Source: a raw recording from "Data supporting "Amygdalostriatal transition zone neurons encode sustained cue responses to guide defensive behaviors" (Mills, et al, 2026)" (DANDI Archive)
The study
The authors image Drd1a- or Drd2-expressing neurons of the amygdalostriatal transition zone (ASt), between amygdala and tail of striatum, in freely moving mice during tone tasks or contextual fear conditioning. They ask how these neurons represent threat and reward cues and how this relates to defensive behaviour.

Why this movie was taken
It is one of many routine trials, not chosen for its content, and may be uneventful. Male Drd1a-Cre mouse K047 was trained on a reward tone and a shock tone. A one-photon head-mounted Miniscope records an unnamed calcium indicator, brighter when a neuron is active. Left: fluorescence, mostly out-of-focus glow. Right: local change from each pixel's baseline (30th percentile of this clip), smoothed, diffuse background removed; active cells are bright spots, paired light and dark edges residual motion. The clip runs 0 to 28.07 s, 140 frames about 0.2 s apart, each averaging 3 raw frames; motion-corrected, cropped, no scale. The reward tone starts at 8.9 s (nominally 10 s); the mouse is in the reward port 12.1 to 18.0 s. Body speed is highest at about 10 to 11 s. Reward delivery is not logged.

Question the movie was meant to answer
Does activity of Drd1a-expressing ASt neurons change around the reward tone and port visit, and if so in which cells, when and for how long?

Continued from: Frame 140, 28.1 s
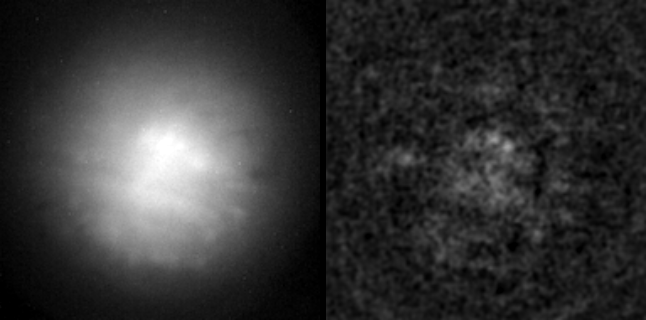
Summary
Drd1a-expressing ASt neurons are probably mostly spiny GABAergic cells, quiet until excitatory inputs converge. Spikes then admit calcium, which clears over one to three seconds. Here single-cell activity was sparse, mostly brief bursts, on top of a slower shared glow.

One lower-flank neuron was active at 0.0 s and burst again from 8.1 s, peaking at 8.3 s, before the tone. The tone at 8.9 s recruited no clear strong response; a weak upper-margin cell rose at about tone onset, but had also fired at 5.3 s. A central neuron fired at 9.9 s, in the same place as at 6.3 s. As the mouse ran, the shared central glow rose by about 5% from 9.5 to 11 s, and a side-flank neuron stayed active from 10.3 to 12.1 s. Another neuron fired within 0.2 s of port entry, peaked at 12.5 s and had nearly cleared by 15.3 s. An upper-edge neuron fired at 17.6 s, just before exit, and probably again at 18.6 s. A different lower neuron fired at 23.6 and about 25.2 s. Much of the central patterning, especially at 18.2 to 19.8 s, probably reflects brain movement.

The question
The movie answers partly. The tone evoked no clear fast population response. The upper-margin cell rose in the frame of tone onset, but the brain shifted in the same step, as it had when this cell fired at 5.3 s, so a cue response is neither shown nor excluded. The central cell's 1 s delay coincides with running. Around the port visit, activity changed in three ways: one neuron was active through the approach and declined at entry, one burst at entry (12.3 s, decaying to about 15.3 s), and one burst around exit (17.6 to 18.6 s, near background by about 20.4 s). The shared glow rose with the approach and returned to its earlier level by about 16 s. Two weak spots persisted from about 13 to 17.4 s, but sustained displacement in the port keeps them uncertain. Similar bursts at 0.0, 6.3, 8.1 and 23.6 s, one trial, and unlogged reward delivery prevent assigning these events to cue, reward or movement.

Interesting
First, several cells repeat without the tone. The lower-flank soma bursts at or before 0.0 s and at 8.1 s, a side-margin cell at 1.2, 8.5 and 24.5 s, and the central cell at 6.3 and 9.9 s, with a weaker rise near 25.5 s. They may receive recurring drive linked to posture or be more excitable. I am fairly sure each lower-flank and side-margin event is one cell, unsure of the cause. Tracking them across all 30 trials against video and head acceleration would test this.

Second, different neurons cover the approach, port entry and port exit, and another side-flank cell stays weakly active for several seconds after exit. They could encode behavioural transitions, but coincidence is possible; my confidence is low. Aligning many entries and exits, with and without reward, against shuffled event times would test it.

Third, the shared glow is highest when the mouse moves: during the run, after exit and at the end. In the neighbouring ventral tail of striatum some D1-expressing neurons respond at movement onset without a tone [PMC9897731], so neuropil calcium is plausible. Displacement was small during the run and at 28.1 s but large at 18.4 s, and focus or blood signals were not measured. Two other mice did not show a clear link between glow and speed in single trials, so my confidence in a neural cause is low to moderate. A calcium-independent reference fluorophore, or two-photon imaging, would separate these.

